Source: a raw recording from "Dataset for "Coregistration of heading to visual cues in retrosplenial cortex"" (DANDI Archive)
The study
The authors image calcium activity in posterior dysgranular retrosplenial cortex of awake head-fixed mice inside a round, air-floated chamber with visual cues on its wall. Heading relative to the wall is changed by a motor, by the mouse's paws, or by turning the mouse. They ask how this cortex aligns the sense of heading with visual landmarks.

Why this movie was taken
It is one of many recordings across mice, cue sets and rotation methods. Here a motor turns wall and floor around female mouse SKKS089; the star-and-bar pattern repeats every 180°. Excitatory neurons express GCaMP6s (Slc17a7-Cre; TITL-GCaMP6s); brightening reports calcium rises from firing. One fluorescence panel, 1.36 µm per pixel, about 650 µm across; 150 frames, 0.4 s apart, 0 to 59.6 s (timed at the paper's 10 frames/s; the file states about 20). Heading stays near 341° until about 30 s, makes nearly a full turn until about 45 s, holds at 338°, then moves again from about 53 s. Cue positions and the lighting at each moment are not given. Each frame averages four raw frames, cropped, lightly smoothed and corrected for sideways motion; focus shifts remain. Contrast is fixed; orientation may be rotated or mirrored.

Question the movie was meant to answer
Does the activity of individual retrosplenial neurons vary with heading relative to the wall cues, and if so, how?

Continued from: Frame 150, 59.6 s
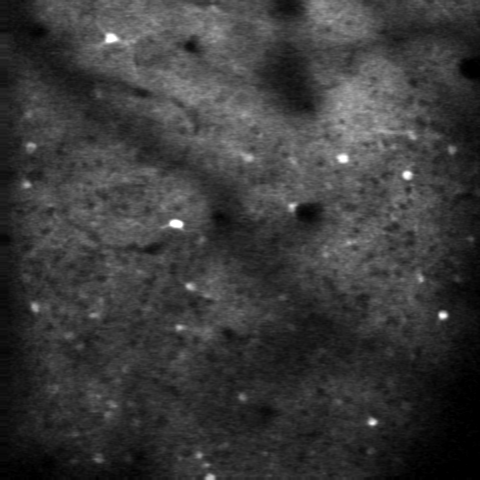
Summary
Excitatory retrosplenial neurons report firing here through GCaMP6s, which brightens as calcium enters and fades as it clears. In other work, this cortex combines visual and head-direction signals.

With heading steady near 341° (0 to about 30 s), neurons already changed which of them were bright. Neuropil across the field rose abruptly several times, most strongly at 29.2 s, and an upper-right group repeatedly faded and recovered. Vessel changes at some transitions show that depth movement contributed, notably after the rises at 7.2, 22.0 and 29.2 s.

During the turn (about 30 to 45 s), several cells brightened at separate times: an upper-right soma near its start, the left cell through 40.0 s, and a soma above-left of the round vessel by 41.2 s. The imaged plane slid steadily away in depth until about 41 s and back by about 46 s. An upper-right group shared a rise near 45.2 s.

At about 338°, tissue movement and neuropil brightening began together at 49.2 s, more somata joined at 50.0 s, and the brain jerked at 50.8 s. It then stayed displaced, mostly by 15 to 40 µm, until about 57 s, with further shared rises at 54.0 and 56.8 s. By 59.6 s, tissue near the original plane was probably back, with an intense upper-left soma and a recovered left cell.

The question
This movie does not establish whether retrosplenial neurons are heading-tuned. Staggered brightening between 30 and 45 s is compatible with tuning, but the one nearly full turn coincides with a slow depth drift, and the second is partial and mixed with movement from about 53 s.

Heading alone cannot explain the activity. The left cell is intense at 0.0 s but a dim ring at 28.8 s, and the bright upper-right soma is weak at 28.8 s yet strong at 50.0 s, all at nearly the same heading. Depth may add to these differences. No cell shows a reliable once-per-turn or twice-per-turn response, so cue-following and unique-heading coding cannot be separated. A two-peaked response would also need care: in rats, two-fold symmetric surroundings give some retrosplenial cells two-peaked tuning that need not depend on vision alone (PMC9761682).

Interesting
1. Shared brightening and tissue movement are linked. Neuropil rises at 7.2, 22.0 and 29.2 s come before depth shifts by up to about 2 s, while at 49.2 s both start in the same 0.4 s frame; rises at 13.2 and 16.8 s bring no clear shift. Arousal or preparation to move could drive both. Confidence is moderate for the order and low for cause. Film pupil, face and paws alongside a calcium-independent red label.

2. Field-wide neuropil rises of about 10 to 20% within 0.4 s recur with heading still, and recruit different somata: the left cell most at 13.2 s, upper-right cells more strongly at 16.8 s. A state-linked input may thus combine with local differences, separate from landmark signals. Confidence is high for the rises and moderate for the recruitment, because depth contributes. Record long stationary periods in darkness and light with focus tracking, then test whether correlation falls with distance and follows pupil size.

3. A far-right soma and the lower far-left soma are bright for much of the time near 340°, weak around 40 s in mid-turn, and return at 44.4 and 47.2 s. They may prefer that heading, or simply lie in the original plane; the far-left cell's dropouts with heading still suggest that depth matters. Confidence is high for the pattern and low for the cause. Repeat many turns with a depth stack and a calcium-independent label.

